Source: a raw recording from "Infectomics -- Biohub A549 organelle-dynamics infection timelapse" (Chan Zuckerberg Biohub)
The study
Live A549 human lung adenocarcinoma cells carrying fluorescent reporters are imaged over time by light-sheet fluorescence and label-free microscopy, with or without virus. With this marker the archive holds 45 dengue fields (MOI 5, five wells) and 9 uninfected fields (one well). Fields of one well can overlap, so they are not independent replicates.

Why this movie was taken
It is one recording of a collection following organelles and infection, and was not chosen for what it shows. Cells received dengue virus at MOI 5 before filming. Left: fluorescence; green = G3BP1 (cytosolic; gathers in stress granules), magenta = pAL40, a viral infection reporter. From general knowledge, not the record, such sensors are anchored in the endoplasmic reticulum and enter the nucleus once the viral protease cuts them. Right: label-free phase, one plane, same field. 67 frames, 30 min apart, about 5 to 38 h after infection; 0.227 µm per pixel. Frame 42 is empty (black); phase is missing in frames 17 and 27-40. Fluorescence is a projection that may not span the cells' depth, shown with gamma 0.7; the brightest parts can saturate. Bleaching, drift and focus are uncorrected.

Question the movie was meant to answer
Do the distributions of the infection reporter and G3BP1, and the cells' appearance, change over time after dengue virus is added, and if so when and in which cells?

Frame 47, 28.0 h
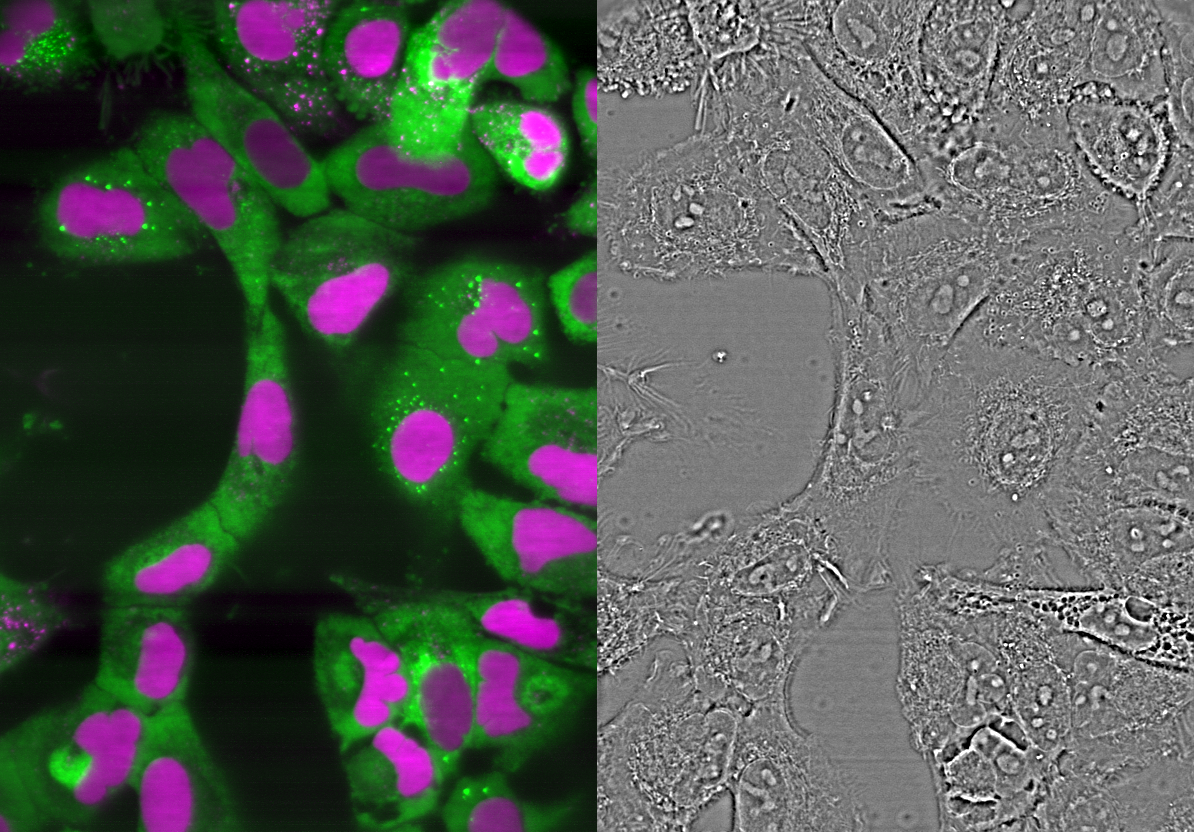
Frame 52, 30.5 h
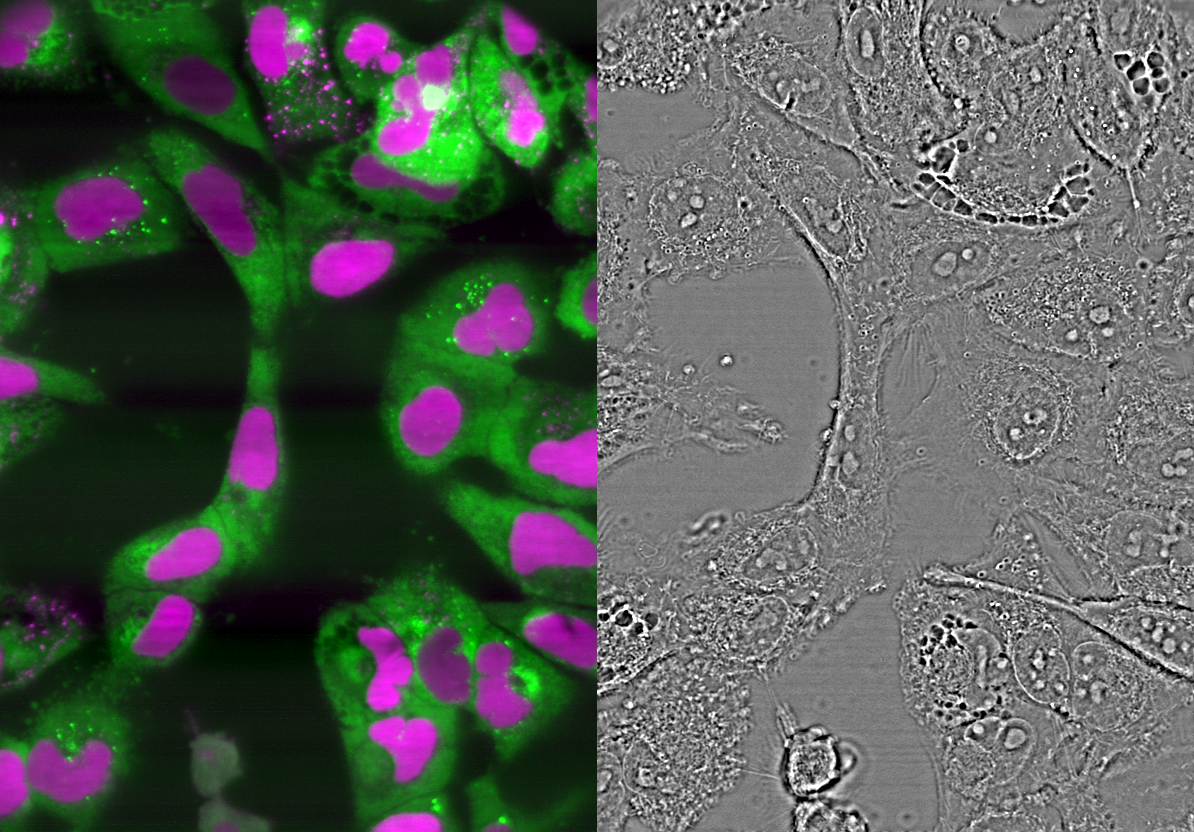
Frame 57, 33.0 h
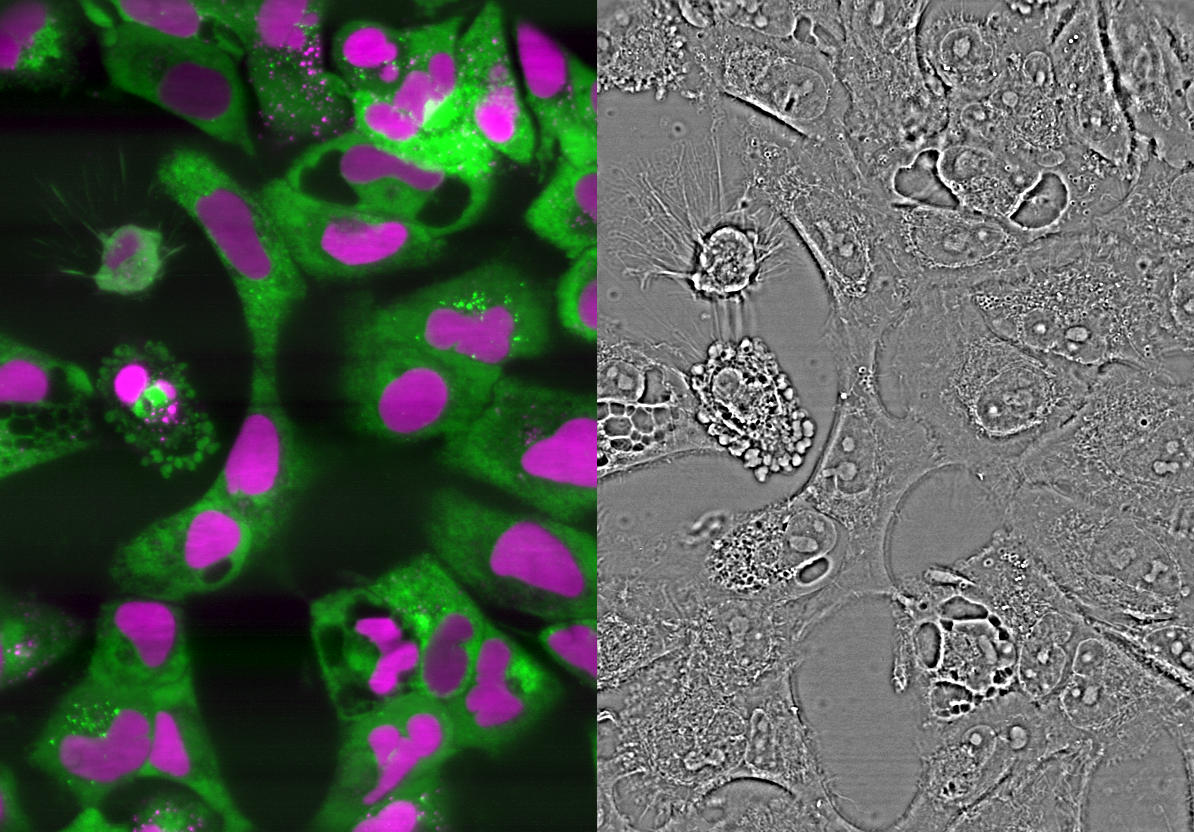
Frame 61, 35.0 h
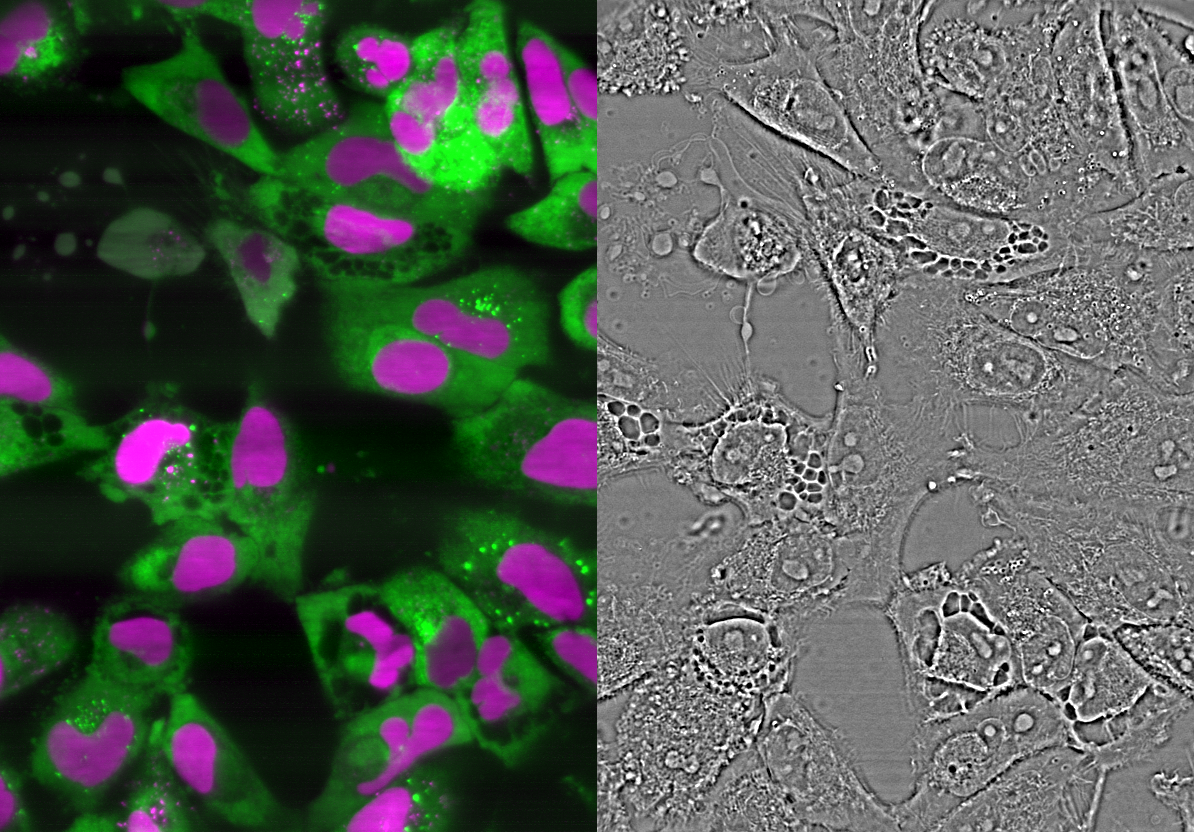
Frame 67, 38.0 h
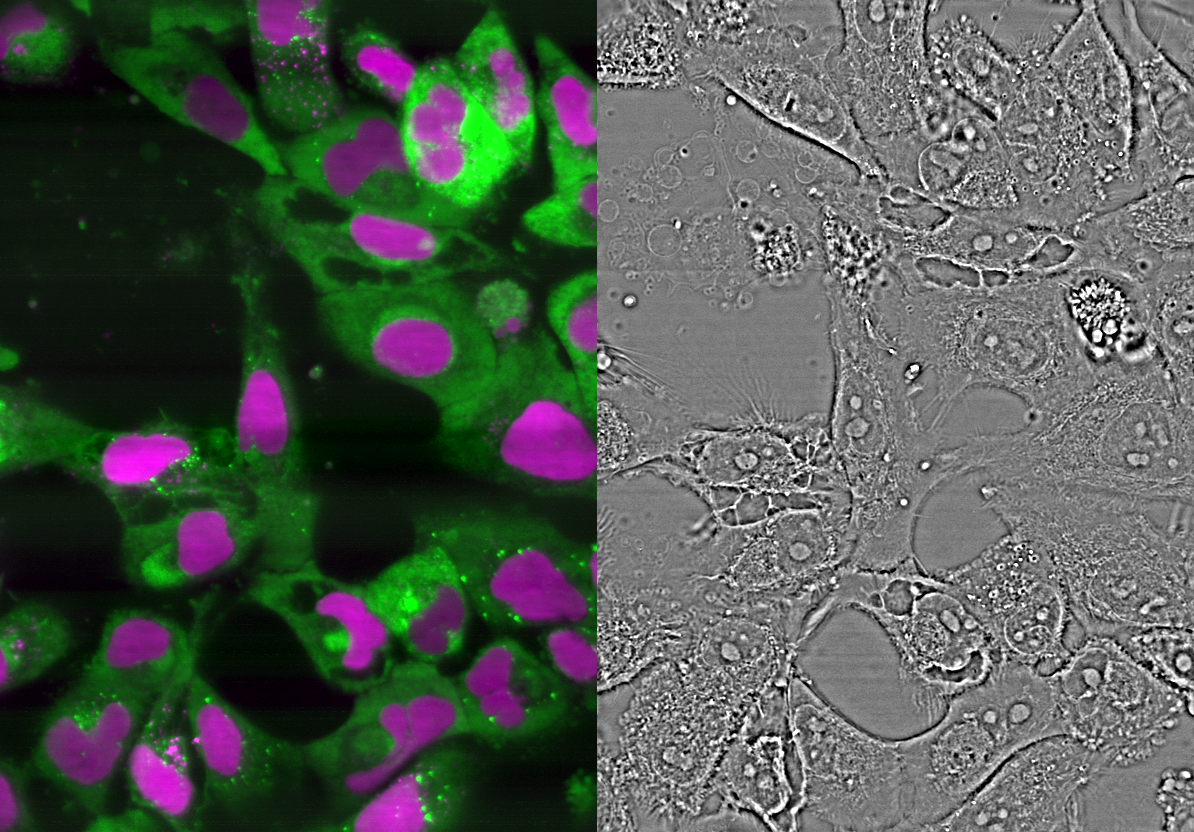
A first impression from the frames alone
A cell with dramatic blebbing and a compacted nucleus recovers. Seen: the cell is spread and vacuolated at 32.0 h. At 33.0 h it is covered in blebs with intense pAL40 in compact bodies and a dense G3BP1 mass beside them. By 34-35 h the blebs retract and a large bright nucleus is present, and it is still attached at 38 h. Neighbours that look similarly blebbed are dead. Inference: possible reversal of an apoptotic programme (anastasis), or only a burst of cortical contractility with the nucleus rotated or squeezed. Phase showed a bounded nucleus, which favours the milder reading. The dense G3BP1 mass later becomes scattered foci, so the granule state also changed.

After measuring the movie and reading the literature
Dengue-infected cell blebs violently, then flattens again
One dengue-infected lung cell pulled in, covered itself in blebs for about an hour while its nucleus looked much smaller, then spread out again and stayed attached for four more hours; this looks more like a burst of contraction than a return from apoptosis, but the cause was not tested.

What could not be tested comes first: no caspase, DNA, membrane-integrity or contractility readout was filmed, so the cause is inferred. Everything below concerns one cell.

The observation holds. A dengue-infected, vacuolated cell crawls in from the left, loses its leading edge at 32.5 h, is covered in blebs at 33.0 and 33.5 h, ruffles and spreads at 34 h, and is still attached at 38 h. Continuous landmarks make a swap of cells very unlikely.

The "compacted nucleus" needs rewording. The pAL40 bodies are mostly lobes of a nucleus already bilobed before the blebs. Its projected area falls from 144 to 59 µm² in one frame and is 145 µm² two hours later; the right neighbour holds steady and an edge-cut left one dips slightly. pAL40 is clipped, so condensation cannot be claimed. Phase keeps a boundary and nucleolus, judged by eye.

Could the display have made this? Not the blebs: they appear in the single-plane phase and in fluorescence. A projection that misses part of a rounded cell could produce some of the nuclear and G3BP1 losses, and 30 min sampling hides the onset.

The best reading, about 65%, is a brief contraction. It starts at the collapsing lamellipodium as the cell parts from a neighbour that rounds, swells, pales and lyses. Blebs alone do not mark death here: in B1 a spindle cell blebs, smooths and blebs again, and newly divided cells bleb and spread. Those cells have low nuclear reporter or are newly divided, so the support is indirect. The counts cut the other way for cells like the target: of 6 inspected interphase cells that abruptly contracted or collapsed, 5 died, and 0 of 3 other dengue movies gave a second bleb-and-respread event, in a search that was not exhaustive. Anastasis stays possible.

The G3BP1 mass was misplaced in time by the first reader. It predates the ring of blebs, shrinks from 41 to 16 µm² and is gone at respreading, while foci rise from 6 to 23; total green in the same circle also falls by about a third, so conversion of mass to foci is not shown. In one B1 cell a mass vanished over two frames without a bleb ring, but foci barely rose. So loss of a mass does not require blebbing; its link to the virus is untested, and the automatic count did not separate infected from uninfected fields.

No paper comes with the record. The nearest result opened is vaccinia-infected cells that contract, bleb and respread; recovery after apoptotic blebbing is known as anastasis. What is left as new is a single late dengue case.

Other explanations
1. Anastasis (caspase activation, then recovery): about 15%. For: blebs, smaller nucleus, recovery, and 5 of 6 inspected collapsing cells died. Against: nucleolus and boundary kept by eye, no fragmentation, recovery within 1.5 h with no removal of virus (the cases in the opened review follow washout of an inducer). Untested, not excluded.
2. Sublethal membrane damage or osmotic imbalance with repair: about 15%. For: vacuoles before and after; transient vacuoles in main f46-50 and B2 f43-47; total green falls about a third. Against: the cell does not swell and pale as its upper neighbour does before lysing by f61-62 (by eye).
3. Two different cells, display artefact or mitosis: together under 5%. Continuous features, two independent channels, interphase nucleus.
G3BP1 mass: loss of a mass can occur without a bleb ring, seen in 1 other cell (B1): area above 180 is 25 -> 4 -> 0 µm² over f54-56, with vacuolation. Against a mass-to-foci change there: foci are 12, 11, 12 over f54-56, reach only 19 at f59-60 and return to 12 at f63 (12-16 at f50-54).

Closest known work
Nearest, PMC5425256 (opened, passages): vaccinia-infected HeLa cells contract and bleb, peak near 3 h 40 min, then respread; F11/RhoC/ROCK driven; it calls such blebbing frequent in viral infections and, for vaccinia, independent of apoptosis. Same: an infected cell blebs and respreads. Left as new: one late dengue-infected cell doing so, mechanism unknown.
PMC6170572 (opened, passages): review of anastasis; cells recover after nuclear condensation, shrinkage and blebbing once the inducer is washed out. Same: morphology. Differs: caspase evidence, washout.
PMC3179504 (abstract only): transient ROCK- and PAK-dependent blebbing in substance P-treated U373MG cells; uninfected.
PMC9640912 (opened, passages): dengue reporter of the same kind, nuclear from about 8 h; my word search gave no passage on blebbing.
PMC10830107 (opened, passages): G3BP1-dependent condensation of viral RNA correlates with disruption of replication organelles; G3BP1 was excluded from the SARS-CoV-2 organelle. A lead only.
PMC10754076 (abstract; opened, one introduction passage): flavivirus perinuclear main replication compartments. A lead for what the mass is, not a match.

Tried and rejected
Bleb score for counting: finds the target (10.0, 8.3) but also vacuolated cells and debris over living cells, so not used as a rate. Candidates inspected: main f47, B2 f50 and A3 f60 are vacuolation; main f62, A3 f49, A3 f52, B1 f39 (y 410) and B1 f51 are deaths; B2 f49 and f55, B1 f39 (y 166) and f43 are bodies or debris over surviving cells. Automatic count of compact G3BP1 masses: 10-26 in uninfected against 15-37 in dengue fields, overlapping; it does not isolate the masses, so it gives no support for virus dependence. By eye I saw large masses beside indented nuclei only in dengue fields, from montages of 1 uninfected and 3 other dengue fields: uncounted and unblinded. Nuclear condensation by brightness: not measurable, clipped.

